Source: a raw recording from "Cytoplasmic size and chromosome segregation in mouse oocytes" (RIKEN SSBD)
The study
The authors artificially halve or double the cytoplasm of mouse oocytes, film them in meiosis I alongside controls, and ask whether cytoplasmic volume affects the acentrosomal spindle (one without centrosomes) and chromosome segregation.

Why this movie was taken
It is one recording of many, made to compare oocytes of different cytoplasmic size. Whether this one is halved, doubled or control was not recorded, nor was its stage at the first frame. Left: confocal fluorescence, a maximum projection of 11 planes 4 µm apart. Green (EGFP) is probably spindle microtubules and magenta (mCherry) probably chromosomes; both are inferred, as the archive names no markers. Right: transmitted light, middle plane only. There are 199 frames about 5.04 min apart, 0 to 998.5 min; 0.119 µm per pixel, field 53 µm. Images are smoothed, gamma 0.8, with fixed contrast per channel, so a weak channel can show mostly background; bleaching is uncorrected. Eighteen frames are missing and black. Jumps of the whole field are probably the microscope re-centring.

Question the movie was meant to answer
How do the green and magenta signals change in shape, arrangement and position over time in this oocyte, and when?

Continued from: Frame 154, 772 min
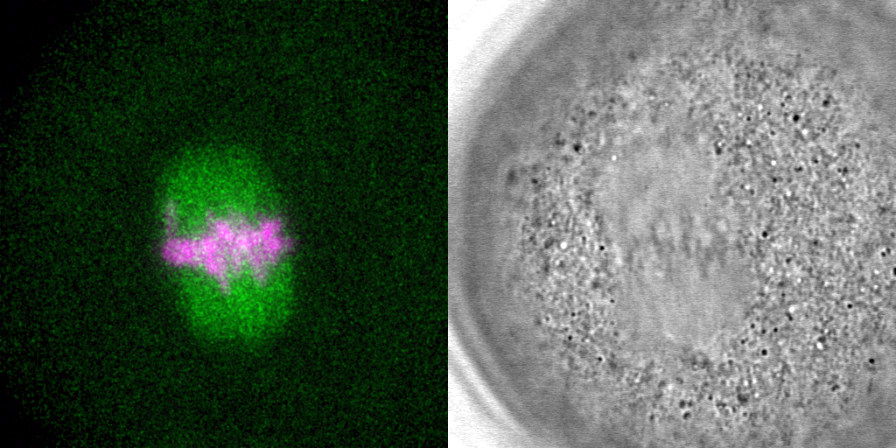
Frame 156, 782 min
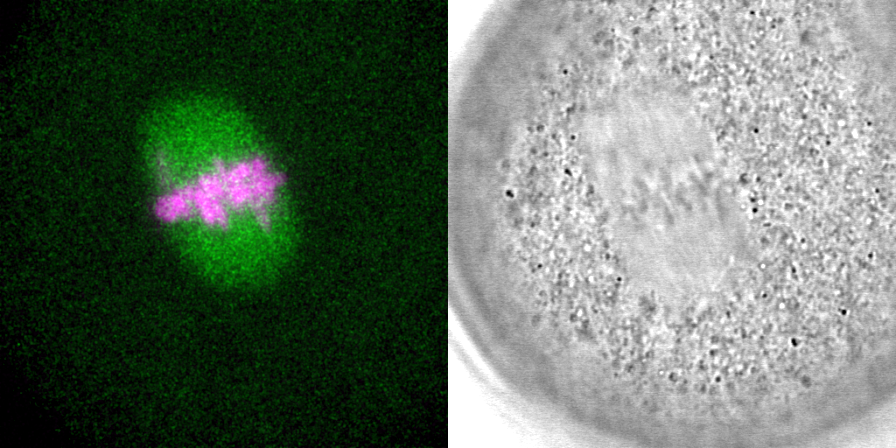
The oocyte is still holding its homologues together, and over these ten minutes its plate keeps nearly the same internal arrangement. The thin rod on one flank still points about 4 µm toward one pole, though it is fainter, and a rod near the opposite flank still extends 3–4 µm toward the other. Their persistence suggests bivalents held stretched along the spindle rather than making momentary excursions. Between them, a thin projection seen at 772 min now looks like a shorter, thicker body, perhaps because it drew back toward the band or overlaps a neighbour. Oblique parallel rods in transmitted light support continued tension toward both poles.

Both caps remain free of chromosomes and the spindle stays near 25 µm long, so anaphase has not begun. The spindle and plate turn together by roughly 10°. Their shift of about 6 µm matches a similar displacement of the cell edge and granules, with the near flank still about 16 µm from the cortex, so it shows no migration.

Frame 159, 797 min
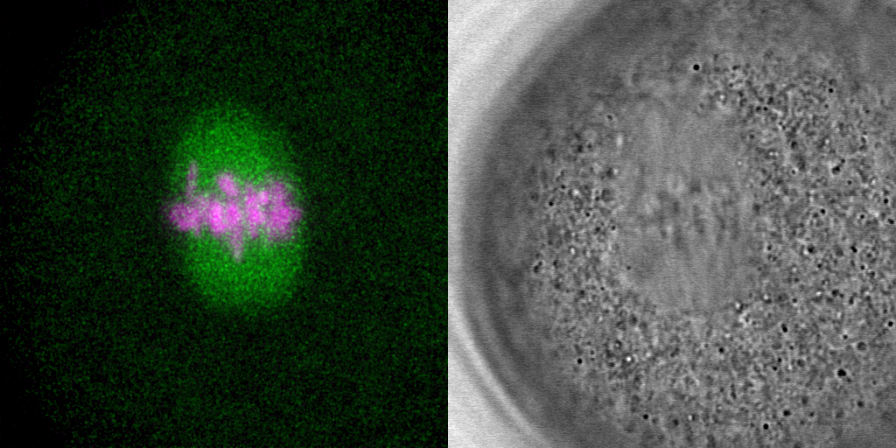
The oocyte keeps its homologues joined for another 15 minutes, while individual bivalents continue to be pulled unequally along the spindle. The thin rod on one flank still reaches about 4-5 µm toward the same pole, as it has since about 690 min, which favours a bivalent held stretched over a brief excursion. Other positions change faster: the rod near the opposite flank is no longer distinct by 787 min, a rounded body there stands out at 792 min and is back in the band by 797 min, and a new thin rod extends about 3-4 µm from the middle toward the other pole. A central body also sits increasingly clear of the band on the first rod's side.

This mixture of steady and shifting bivalents suggests that kinetochore pulls remain unbalanced, although a slight roll of the plate could reveal some and hide others. Both caps stay chromosome-free and the spindle remains near 25 µm long, so anaphase has not begun. Spindle and plate turn together by about 15°, with no clear approach to the cortex.

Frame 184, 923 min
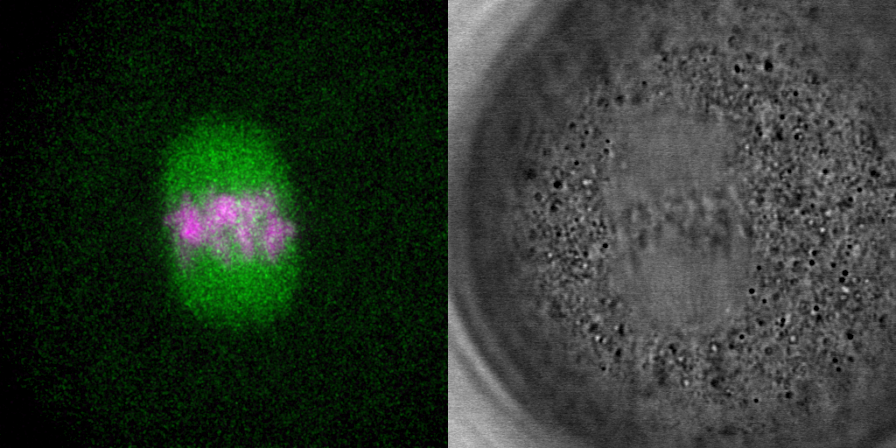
The oocyte is still holding its homologues together, now more than 14 hours after germinal vesicle breakdown, and its bivalents skew across the spindle before evening out again. The long flank rod fades to a faint streak by 817-837 min and is no longer distinct by 857 min. It had stood out since about 691 min, so it lasted over two hours before shortening, rejoining the band or turning out of view. A bivalent held stretched that long suggests a stable but unbalanced attachment rather than a passing excursion.

At 827-837 min one flank of the band sits 2-3 µm nearer one pole than the other, more than the spindle's tilt explains. This eases by 852-883 min. The band is hardly deeper than before: its dense part is about 6 µm deep at 797 min, 7 µm at 827 min, 6 µm through 852-903 min and nearly 7 µm at 923 min. Many bivalents may now be stretched together, as the parallel rods in transmitted light suggest, although individual outlines are harder to resolve.

There is no chromosome-free gap within the band and no two sets moving apart. The spindle stays near 25 µm, with broader, flatter poles, and has not approached the cortex. Sustained checkpoint signalling or imaging stress could explain the delay.

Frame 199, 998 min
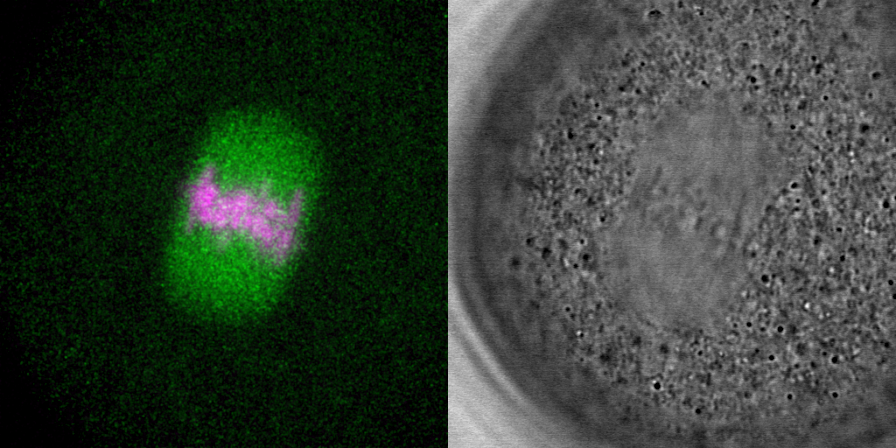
The oocyte ends the recording with homologues still joined in a metaphase I-like plate, roughly 16 hours after germinal vesicle breakdown. No two chromosome sets move apart and no polar body is seen. Other oocytes recorded in this study enter anaphase about 6.5–7 hours after breakdown, so this one is long delayed or arrested; this movie cannot separate sustained checkpoint signalling from imaging stress or another block.

The plate changes little. Rim bivalents whose tips protruded at 923-938 min lie within the spindle outline by 948 min, but the band's overall span stays near 14–15 µm, so these are local adjustments or slight rolling rather than continued narrowing. On one flank, long thin bodies run along the spindle edge through most of the interval, consistent with bivalents stretched toward both poles. Separate clumps are distinct again by 973 min, so bleaching alone does not explain the poorer resolution before 923 min.

Spindle and plate tilt together by about 25°. The spindle stays near 25 µm long and broad-ended, and its estimated distance from the oocyte's centre does not change.

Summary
A mouse oocyte left prophase arrest, built a spindle without centrosomes and gathered its bivalents at the equator, but never separated homologues. Two microtubule foci, probably organising centres, reached the nucleus by 40–45 min. The nucleus broke down at about 45–55 min, when the nucleolus vanished and granules invaded. Microtubules then grew among the chromosomes, probably nucleated by chromatin and organising centres, forming a ball by 76–96 min. The ball lengthened to about 25 µm by 106 min and became a broad-ended barrel by 121 min.

Bivalents first spread over the spindle, congressed at 146–161 min, formed a loose belt by 187–237 min and a compact band by 257 min. An end-on view at 303–383 min showed bivalents inside the equatorial disc as well as at its rim. The plate then loosened and tightened repeatedly, probably as kinetochore attachments were corrected, while the spindle turned with its chromosomes. Homologues were still joined at 998 min, about 16 hours after breakdown; three other oocytes recorded in the study entered anaphase about 6.5–7 hours after theirs.

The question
The movie answers largely. Assembly is clear: chromatin lies in an intact nucleus at 0 min, scattered bivalents on a microtubule ball at 96 min, an elongated spindle at 106 min, a belt at 237 min and a compact band at 257 min. The later plate fluctuates, with a stray bivalent at 454 min, a narrow band at 656 min and a skewed one at 827–837 min. Spindle length stays near 25 µm in side views, while its width falls from about 18 to 15.5 µm.

Position is partly resolved. The in-focus section of cytoplasm around the spindle shrinks mainly by about 212 min, so the spindle probably moved off centre then. Afterwards its estimated distance from the oocyte's centre stays roughly 25 µm, so later shifts, including the one at 610 min, are best read as rolling of the oocyte.

Segregation is not seen. The oocyte is about 70 µm across, against about 58 µm for another in the set, so it is probably not halved; its group remains unknown and no effect of cytoplasmic volume can be judged.

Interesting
1. The oocyte holds a metaphase I-like plate for hours without anaphase. The absence through 998 min is clear; its cause is not. Unattached kinetochores could sustain checkpoint signalling, which one bivalent can do in mouse oocyte halves (PMC3220673), or imaging could stress the cell. Cyclin B and MAD2 reporters, an MPS1 inhibitor and rarely imaged siblings would separate these.

2. Bivalents keep leaving and rejoining the band, and one flank rod persists for over two hours, from about 691 to 837 min. Unequal kinetochore pulls are a likely cause, with moderate confidence, since tilt changes overlap. Kinetochore tracking in finer z-stacks and cold-stable microtubule assays would test attachment.

3. The plate narrows from about 21 µm at 257 min to 16–17 µm by 414 min and 14–15 µm by 761 min, then holds. Rim bivalents that protruded come within the spindle outline, and the spindle itself thins. Inward recruitment continues long after spindle length is set; confidence is moderate, because the disc may not be round. In other mouse oocytes bivalents in the inner equator stretch earlier than outer ones (PMC12457643). Three-dimensional tracking, with graded KIF11 inhibition, would test whether spindle shape drives it.

